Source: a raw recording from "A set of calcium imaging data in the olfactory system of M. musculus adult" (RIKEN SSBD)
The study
Two-photon GCaMP imaging of the living adult mouse olfactory system, from sensory neurons to mitral/tufted cells, comparing activity during nasal airflow and during odors at several dilutions.

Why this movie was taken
It is the blank (no odor, inferred from the file name) in a concentration series with amyl acetate and ethyl hexanoate. The mouse is tracheotomized, with artificial sniffing at one cycle per 0.6 s (inferred). GCaMP3 reports calcium in mitral/tufted cells, inferred to be dendrites in glomeruli. Both panels show the same 445 x 24 µm strip (0.66 µm per pixel, enlarged 3x). Top: gray fluorescence, fixed contrast, lightly smoothed. Bottom: dF/F against the 48-53 s mean, 4 µm blur: black no change, red +30%, yellow +80%, white +150% or more, blue -25%, cyan -50%. The 206 frames, 0.107 s apart, each average 3 scans and cover 48.0-69.9 s of a 73 s recording. Stimulus and breathing times are not recorded; odor onset near 55 s is inferred from odor trials. Motion and bleaching are uncorrected, and the detector offset is not subtracted, so dF/F sizes are approximate.

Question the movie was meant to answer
What does the mitral/tufted signal do over time and along the strip when no odor is given?

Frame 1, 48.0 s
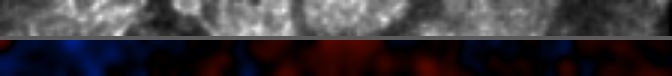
Mitral and tufted cells, the output neurons of the olfactory bulb, each send an apical dendrite into a glomerulus. There it branches into a tuft and receives glutamate from sensory axons that share one odorant receptor. The GCaMP3-filled neuropil here fits such tufts: several finely textured domains, roughly 60-75 µm across where both borders are clear, are separated by dim gaps that probably hold unlabelled periglomerular cells, glia and vessels. Mouse glomeruli have a median effective diameter near 78 µm [PMC12686850].

In other work, nasal airflow alone can drive sensory neurons, partly through their mechanical sensitivity, while periglomerular and short-axon cells shape or suppress the output cells. Artificial sniffing should therefore keep delivering input even in clean air. This blank asks how much calcium signal arises from airflow and the bulb's own activity, against which odor responses can be judged.

At present the tufts appear to be near rest. One end glomerulus sits about 4% below its 48-53 s mean, the rounded central one about 5% above, and the others are mixed, with no strong calcium rise anywhere. The grouping by domain hints that tufts within a glomerulus share input, so neighbours may be at different points in their ongoing fluctuations. One frame cannot separate this from noise or slight tissue movement. GCaMP3 should smooth single 0.6 s sniffs without erasing them: its signal decayed in about 0.2 s in beating heart cells [PMC4630588].

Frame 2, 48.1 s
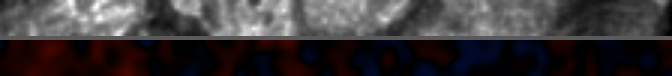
The end and central glomeruli change in opposite directions within 0.1 s, but the steps are too small to call a response. The end glomerulus goes from about 4% below its mean to 4% above it, while the rounded central one loses its 5% excess and becomes mixed. Sideways movement of the tissue is a poor explanation: it stays within about 0.1 µm in these two glomeruli through the rhythm of this recording, and even 0.4 µm would alter their brightness by less than 0.5%. A small focus change remains possible.

The tufts may instead be following airflow at different moments, with fresh sensory input reaching the end glomerulus as calcium is cleared from the central one. A fall of 5% in one step is compatible with GCaMP3, whose signal decays over roughly 0.2 s in other cells [PMC4630588]. The domain-wide grouping therefore still fits shared input within each glomerulus, but such input should persist or recur with the sniff cycle.

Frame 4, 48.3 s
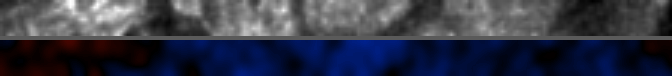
The glomeruli are moving in different directions. Tufts in the end glomerulus rose a little further at 48.2 s, then fell back toward their mean by 48.3 s, while most of the others sank steadily, the central one to roughly 9% below its mean. The split falls near the end glomerulus's border, as expected if each glomerulus follows its own sensory input. In other work, mitral and tufted cells lock to different phases of the sniff [PMC7378796], so the end glomerulus may have just passed its peak while its neighbours' calcium is being cleared.

The coarse neuropil pattern stays in place as the decline builds, which makes sideways movement unlikely. Yet the dim gaps darken a little too, so out-of-focus light, a small focus shift or a blood-flow change could contribute. Repetition about every 0.6 s would favour airflow-linked activity, though pulsing tissue could share that rhythm.

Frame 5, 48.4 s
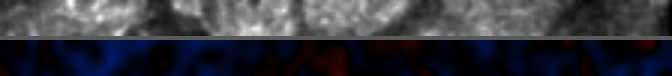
The glomeruli have swapped direction within 0.1 s. Tufts in the central glomerulus climbed from about 9% below their mean to just above it, and its neighbours came most of the way back, while the end glomerulus fell from slightly above its mean to about 3% below. A fresh volley of sensory input could lift mitral and tufted calcium this fast, and the next sniff may have just reached the central group.

The end glomerulus's fall, from 7% above to 3% below its mean over 0.2 s, is fast but not too fast for GCaMP3 after a small, brief calcium rise. The dim gaps, which had darkened with the central tufts, recovered with them, so some light from out-of-focus neuropil or a small focus change still contributes. The opposition between the two glomeruli is real in the signal and fits different sniff phases, although one reversal does not prove a neural origin. No sustained response has appeared.

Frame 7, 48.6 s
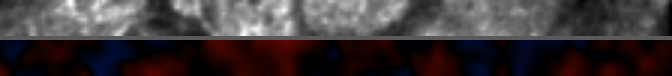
The rise in tuft signal is passing along the strip, not lifting every glomerulus together. The rounded central glomerulus and the tissue flanking it climbed weakly above their mean at 48.5 s while the end glomerulus was still low. By 48.6 s the central one had slipped back toward its mean, the glomerulus between them had risen, and the end glomerulus had largely recovered.

The central-high, end-low state at 48.5 s resembles 48.0 s, and the shift that followed resembles 48.1 s. That is a first hint of recurrence near the 0.6 s sniff, and probably fits airflow-driven input reaching mitral and tufted cells of different glomeruli at different phases. One repeat is thin evidence, though. Because the trachea is cut, the animal's own breathing is separate from the artificial sniff but may have a similar period and rock the bulb. The dim gaps brightened too, which favours some movement or out-of-focus light.

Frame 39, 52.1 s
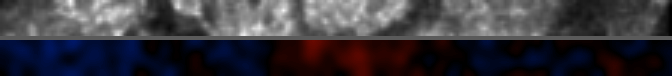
The mitral and tufted cells have kept the same resting state over about 3.5 s of clean air. Their tufts keep the same layout and similar brightness, and no glomerulus has gained or lost signal lastingly. A weak rhythm, within about 10% of the mean in each glomerulus, runs on top of this baseline.

The central glomerulus rises above its mean at 51.5 s, the end glomerulus follows at 51.7-51.8 s as the central one sinks, most of the strip is low at 52.0 s, and the central-high, end-low state returns at 52.1 s. This order matches the earlier frames, so recurrence near 0.6 s no longer rests on a single repeat. Airflow-driven input reaching glomeruli at different sniff phases would fit. The end glomerulus peaks about 0.24 s after the central one, close to opposite phase, so which of them leads depends on where the sniff begins.

Much of the rhythm is probably neural. Sideways movement is too small to produce it. In odor trials of this same field the central glomerulus's swing shrinks to a half or less while its neighbours respond, which rocking tissue would not do. A small focus change in step with airflow could still add to it.

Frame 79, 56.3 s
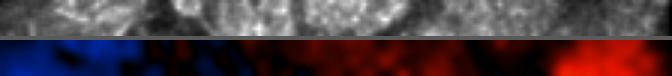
One glomerulus has now left the resting state. At the opposite end of the strip from the end glomerulus followed so far, a domain about 60 µm wide, near its 48-53 s mean at 52.1 s, shows a first small pulse at 55.3 s and a much larger one at 55.8 s. It then stays above its mean through a whole cycle, falling from about 25% to 11% above baseline, and is climbing again now. The central glomeruli keep cycling around their means, the end glomerulus has begun to sink below its own, and the layout is unchanged, so a general focus drift explains this poorly.

Tufts there have probably begun receiving stronger input from one receptor type, renewed at each sniff. The rise falls at the inferred stimulus time. In odor trials of the same field this domain also pulses from about that time, with either odor and no more strongly than here. That favours something every trial shares, such as a flow or pressure change at the valve, the carrier air or a contaminant in the line, over leftover test odor. Receptor neurons are mechanically sensitive [PMC8007577], so a flow change could act directly. A spontaneous burst is unlikely. The pulses swing about twice as far as at rest even relative to the raised signal, which movement of brighter tissue alone would not give.

The first note read dim tissue as unlabelled gaps, but some of it here evidently contains weakly fluorescent, responsive neuropil.

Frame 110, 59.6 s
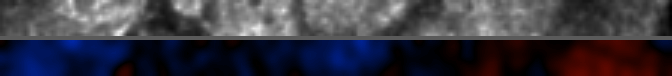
Activity is weaker in the tufts that had left rest, but has not ended. Through a full cycle around 59 s that domain still stays above its 48-53 s mean, swinging from roughly 6% to 18%, against 11-26% near 56 s. Most of the decline came before about 58.3 s, and the last pulses are nearly equal. Each sniff probably still renews its input, with less effect. Sensory adaptation, or presynaptic inhibition of the axons by periglomerular cells, would fit an early decline to a plateau. A small patch beside the central glomerulus also runs about 5% above its mean, a weaker companion to the same episode.

The end glomerulus at the opposite side has stayed below its mean throughout the cycle since about 56.1 s, now by roughly 6-12%. In other work, individual mitral and tufted cells are inhibited by a scattered few of the surrounding glomeruli, at distances up to about 1 mm [PMC6367436], so suppression across this strip is plausible. Less airflow-driven input to this glomerulus is another possibility. It responds strongly to ethyl hexanoate in other trials, so its fall is not what residual ethyl hexanoate would produce.

Bleaching fits poorly, because the central glomeruli still cross their means in the same rhythm. Both changes largely stop at the borders of their domains and are not graded along the strip, which also speaks against a simple tilt. A local focus change at the end glomerulus, whose texture has altered slightly, cannot be excluded.

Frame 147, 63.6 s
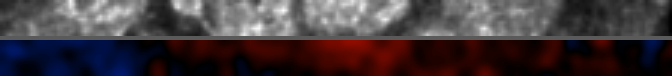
The mitral and tufted cells have returned to roughly the rhythmic resting state seen before 55 s. Tufts in the active domain gave two more full pulses, at 60.1 and 60.6 s, then a weaker one at 61.1 s, and were back at their mean by about 61.6 s. They now stay within about 5% of it, so their extra drive has ended. After several nearly equal pulses, so abrupt an end looks more like input being withdrawn than adaptation running to completion. In odor trials of this field the main odor responses begin to fall at about the same time, so delivery through the stimulus line probably stopped here too.

The end glomerulus recovered within about half a second of this, crossing above its mean near 62.0 s and again at 63.2 s as the central one sinks, then dipping again as the central one climbs to about 10% above. If short-axon and periglomerular cells had been suppressing it, their inhibition would be expected to lift as the driving input ended. The recovery also argues against bleaching, which would not reverse. The matched timing links the two ends but does not show how, since both could follow the same change in airflow.

The rhythm continues in its original order, with slightly higher central peaks than before.

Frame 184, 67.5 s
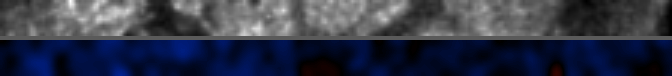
The mitral and tufted cells remain in their rhythmic resting state, and the domain that was active near 56 s has not switched on again. Its tufts stay within about 6% of their 48-53 s mean, mostly just below it. The central glomerulus still comes up first in the cycle, peaking near 9% above its mean at 67.1 s. It then sinks while the end glomerulus climbs back toward its own mean, and most of the strip is weakly low at 67.4-67.5 s.

The end glomerulus has drifted both ways on a slower time scale. Its peaks reached about 8-10% above the mean at 64.3-65.0 s, as high as at any time in the recording so far, and then sank until it was about 10% down at its lowest near 67.2 s and peaked below its mean in the latest cycle. The central glomerulus did not sink with it, so bleaching is an unlikely cause; local focus drift or a slow change in input could each do this. Because the end glomerulus is low again while the formerly active domain is quiet, lateral inhibition from that domain is not needed for a dip, although this one has lasted only about one cycle so far, against more than five seconds earlier.

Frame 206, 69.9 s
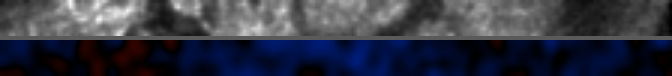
The mitral and tufted cells end the recording in the same rhythmic resting state, with no new sustained response. In this last cycle tuft signal rises first in the central glomerulus, reaching about 7% above its mean at 69.6 s while the end glomerulus is still low. The rise then spreads weakly along most of the strip, and the end glomerulus peaks about 4% up at 69.8 s as the central one falls. By 69.9 s most tufts are below their means again and the end glomerulus is back at its own.

The end glomerulus has risen above its mean repeatedly since 68.0 s, so its low spell was temporary, which argues against progressive bleaching and favours slow variation in focus or input.

The formerly active domain remains near baseline. Clean air therefore gave a persistent 0.6 s rhythm, one transient rise and an overlapping dip at the opposite end. The rhythm keeps such a steady period that it most likely follows the artificial sniffer. Airflow-driven input at different sniff phases probably supplies much of it; the central signal's fall within about 0.3 s is compatible with GCaMP3, and small focus changes driven by the same airflow may add to it.

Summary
Mitral and tufted cells collect sensory input in glomeruli, each served by axons sharing one odorant receptor, while periglomerular and short-axon cells adjust their output. From 48 to about 55 s their tufts stayed near rest with a weak rhythm of period 0.60 s, within about 10% of the mean in each glomerulus. The central glomerulus peaked first and the end glomerulus about 0.24 s later (48.5-48.7, 51.5-51.8 s), and the same order returned at 63.0-63.2 and 69.6-69.8 s. Airflow-driven input at different sniff phases fits this. GCaMP3 is fast enough to follow it, and sideways tissue movement is too small to produce it, though focus changes may contribute.

One domain at the opposite end departed from this. Its first small pulse came at 55.3 s, its strongest (about 25% above baseline) at 55.8-56.4 s, and its last at 61.1 s. Eleven pulses, about 0.6 s apart, rode on a raised baseline that declined until about 58.3 s, held a plateau near 18-20% at the peaks, and then stopped within two cycles. The early decline suggests adaptation; withdrawal of input better explains the end. A small patch beside the central glomerulus rose about 5% with it, and the end glomerulus sank about 7% on average from 56.1 to 61.4 s. No other domain showed a comparable sustained rise.

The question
Largely answered for what happens, not for why. Over most of the strip, the blank gives no sustained response, only 0.6 s fluctuations within about 10% of the 48-53 s mean that differ in timing between glomeruli (48.0, 48.4, 52.1, 63.6, 69.9 s). The exceptions are one domain about 60 µm wide, raised from about 55.2 to 61.3 s (56.3, 59.6 s frames), with its small companion patch, and the end glomerulus, lowered over nearly the same time. The same domain also pulses from about 55 s in all four odor trials examined from this field, with amyl acetate or ethyl hexanoate and no more strongly than here. The blank is therefore not silent, and odor responses in that domain must be judged against this signal. Its cause is unresolved: stimulus and breathing times are missing and there is one blank trial. Sizes are approximate, because the detector offset is not subtracted.

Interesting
1. The blank response is confined mainly to one domain and lasts about 6 s, the span of the strong odor responses in other trials. I am confident in the rise and in its link to stimulus delivery. Residual test odor explains it poorly: the end glomerulus, strongly driven by ethyl hexanoate, falls, and the domains strongly driven by amyl acetate stay near baseline. A flow or pressure change, carrier air or a contaminant in the line is more likely. Repeat blanks with clean tubing, solvent alone, and a dummy valve, with logged timing.

2. The pulses double during this rise, from about 3% to 6% of the signal in amplitude, so they grow more than the brightness does. This fits each sniff renewing sensory drive, with moderate confidence; a small focus change is not excluded. Change or pause artificial sniffing, and record a calcium-insensitive red marker.

3. The central and end glomeruli are nearly in opposite phase, with the same 0.24 s lag before odor in all five trials. The lag is secure, but calling one the leader is a convention. A largely neural origin is likely: in odor trials the central rhythm shrinks to a half or less while other glomeruli respond, and the end glomerulus's rhythm shrinks to about a quarter after ethyl hexanoate, which movement alone would not do. Record sniff pressure, then block nasal flow or glutamate receptors; whatever rhythm survives blockade of the receptors is movement or does not depend on sensory input.

4. The end glomerulus's dip overlaps the other domain's activity. Lateral inhibition is possible, but a shorter dip near 67 s came without it, and the dip appears with the 1:300 but not the 1:2700 amyl acetate trial. Confidence is low. Repeat the blank, and silence short-axon cells.

